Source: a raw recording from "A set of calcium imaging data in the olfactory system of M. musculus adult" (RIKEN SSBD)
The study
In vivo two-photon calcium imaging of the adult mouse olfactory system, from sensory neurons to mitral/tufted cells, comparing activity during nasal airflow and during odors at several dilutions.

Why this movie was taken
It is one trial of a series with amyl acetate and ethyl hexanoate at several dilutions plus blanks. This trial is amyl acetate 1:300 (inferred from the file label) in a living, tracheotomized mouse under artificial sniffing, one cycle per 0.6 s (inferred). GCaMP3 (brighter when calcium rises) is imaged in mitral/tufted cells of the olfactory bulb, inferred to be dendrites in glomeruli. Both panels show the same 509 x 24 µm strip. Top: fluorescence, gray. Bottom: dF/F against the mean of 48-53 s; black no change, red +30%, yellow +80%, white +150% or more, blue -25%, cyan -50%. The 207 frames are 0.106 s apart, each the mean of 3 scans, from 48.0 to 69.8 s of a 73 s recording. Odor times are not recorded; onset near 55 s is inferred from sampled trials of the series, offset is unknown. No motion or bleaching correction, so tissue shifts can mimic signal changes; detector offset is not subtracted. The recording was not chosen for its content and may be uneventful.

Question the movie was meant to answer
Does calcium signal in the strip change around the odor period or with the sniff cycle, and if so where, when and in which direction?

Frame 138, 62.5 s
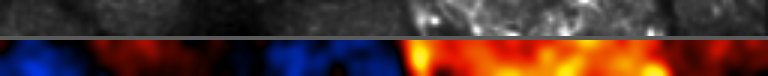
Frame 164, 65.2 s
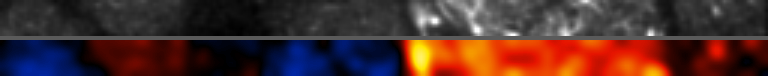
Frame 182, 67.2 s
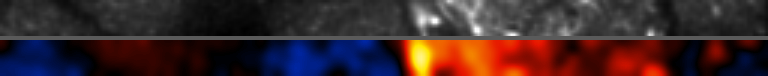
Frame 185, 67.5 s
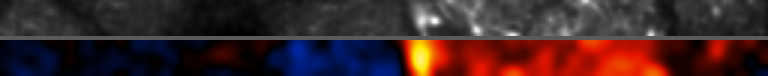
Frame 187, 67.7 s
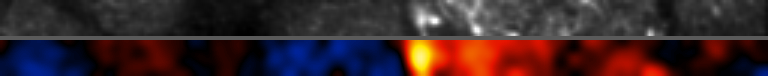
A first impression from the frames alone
One glomerulus reverses its sniff phase after odor, and the reversal outlasts the mean calcium elevation. Seen: before odor the in-between glomerulus rises and falls with the bright neuropil (both low at 50.8 s, both high at 51.1 and 51.7 s). After odor they alternate: bright neuropil high at 67.7, 68.3 and 69.0 s, in-between glomerulus high at 67.5, 68.0, 68.6 and 69.3 s. The notes measured that the far patch keeps its old timing, so the in-between glomerulus is the one that moved. At the end its mean is almost back to baseline but its phase is still reversed, so timing seems to keep a trace of the odor longer than calcium level does. Established: mitral and tufted cells can lock to opposite sniff phases, partly through glomerular inhibition. Inference: odor may have changed which cell class dominates the pooled signal, added inhibition at the old peak, or left slow odor-driven sensory input at a later phase. A shared focus shift does not easily reverse one glomerulus only.

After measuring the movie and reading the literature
Odor flips a glomerulus's sniff timing for seconds
In one recording, after an odor, one smell-processing unit in the mouse brain pulsed about half a sniff out of step with its former timing, and it was still reversed when its average activity was nearly back to normal; what causes this is untested.

What could not be tested comes first. There is no airflow or odor trace, no sensory axon or cell-class signal, no calcium-insensitive reference, and no repeat of the same condition. The reversal is seen; its cause is not.

Air pulses drive a rhythm of calcium signal in these glomeruli at about 1.67 Hz even without odor. In the amyl acetate 1:300 trial, the in-between glomerulus at first peaks with the dim glomerulus and close to the bright neuropil. From odor onset it slides later, reaching +176±3 degrees at 63-66 s and +195 degrees at 67-69.8 s. Odor-free windows stay within 7 degrees; uncertainty in the sniff frequency adds roughly 15 degrees or more, but does not remove the effect. Its modulation at the end (0.13 of baseline) is as strong as before (0.10), while the mean has fallen to about +6%. Lateral motion explains about 1% of the pattern, the reversed area ends at glomerular borders, and averaging three scans passes 95% of this rhythm without reversing it.

The reader's support was partly wrong. The far patch ended 135 degrees earlier and the bright neuropil 48 degrees earlier; the dim glomerulus was the stable one.

Across all odor trials, 15 of 24 glomerulus-trials kept a clear late rhythm. One reversed almost fully, three moved more than 90 degrees, two more moved about 50, and ten stayed within 20. In the blank, none of six moved. The same glomerulus did not reverse in the other three odor trials; with amyl acetate 1:900 it began to slide and then lost its rhythm. Two of the three large shifts, small in amplitude, remained with the mean at baseline.

Subtracting the original rhythm leaves an opposite component 2.6 times larger. I favor prolonged excitation with weakened drive and sniff-locked inhibition at the former peak (40%), barely ahead of late or lingering sensory input (38%). Against a simple rule, the far patch with ethyl hexanoate 1:100 stays elevated without shifting, bright shifts equally at both amyl acetate doses, and different glomeruli move in different directions.

Odor-evoked phase shifts, adaptation delays and persistent activity are known. The nearest paper opened, PMC7378796, describes timing shifts during odor. A slow half-cycle delay outlasting most of the calcium rise is what is left, from one trial. The probable source, Iwata et al. 2017, could not be read and may show it.

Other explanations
1. Late or lingering sensory input (odor in mucus or tubing, delayed receptor response, or receptor cells overdriven at the inhalation peak), about 38%. For: gradual delay; adaptation is known to delay responses (PMC4672005). Against: about 0.3 s here versus medians of 4-24 ms there. Cannot be excluded without axon imaging.
2. Change in which mitral or tufted dendrites dominate the pooled signal, about 14%. For: the classes differ in sniff-locking (PMC7378796). Against: phase is near uniform across the glomerulus; fine intermixing remains possible.
3. Light or neuropil from neighbors, under 4%. During odor the neighbors moved earlier, this one later; amplitude dips at both borders.
4. Motion or focus, under 3%. Lateral gradients explain about 1% or less; no calcium-insensitive reference exists, so axial shift is argued against only by the glomerular borders and the blank.
5. Clock error, averaging, scaling or chance, under 1%. Three-scan averaging passes 95% of a 1.671 Hz rhythm. A faster rhythm (7.78 or 11.12 Hz) could alias, but would have to match the sniff clock in every movie.

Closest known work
Nearest opened: PMC7378796 (passages). Same: sniff-locked mitral/tufted activity, with odor-evoked shifts of timing that differ by cell class. Differs: passages concern responses during odor in single cells, described as phase advance; no slow reversal lasting after odor. What is left as new: a slow, lasting, near half-cycle delay in one glomerulus, seen once.
PMC4672005 (passages): adaptation lowers and delays mitral/tufted responses by medians of about 4 ms (15-24 ms for sharp ones). Same direction; far smaller and during odor.
PMC8059884 (passages): glutamate input to mitral/tufted dendrites can return slowly after odor offset. Same: prolonged drive; differs: no phase reversal in the passages.
PMC7485133 (passages): persistent discharge after odor and class differences in respiratory timing. Differs: no phase inversion in the passages.
PMC6397952 (passages): history-dependent ON/OFF concentration-change cells; differs: spike counts per sniff.
PMC6597857 (one passage): artificial inhalation imaging at 0.25 Hz with minimal adaptation; the passage has no post-odor phase.
PMC3610170 (passages): glomerular calcium predicted from sniff-triggered responses with habituating amplitude; no reversal in the passages.
Iwata et al. 2017 (no PMC id, not opened): likely closer than any of these.

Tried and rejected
Rejected: 'far patch keeps its old timing', 'only one glomerulus moved', abrupt switch. Rejected as explanations: lateral motion, saturation, neighbor light, clock drift, averaging. Withdrawn from my own first draft: dose dependence, since bright shifts equally at both Aa doses. Weak late phases not counted: mid in all four odor trials, far and in-between with Aa 1:900, bright and far with Ehx 1:900, left with Ehx 1:100; among these the in-between glomerulus at 63-66 s reads -142±26 (amplitude 0.016). Null windows are wider elsewhere (mid -24 to +28, left -27 to +14, bright -20 to +17 deg), so shifts below 30 deg are not interpreted. A check returned nothing and was rerun as a check. Ten searches found no such report; absence is limited to the open collection. Pre-odor phase is normal in every movie (5 to 18 deg from dim); trial order is unknown, so recovery is not shown.

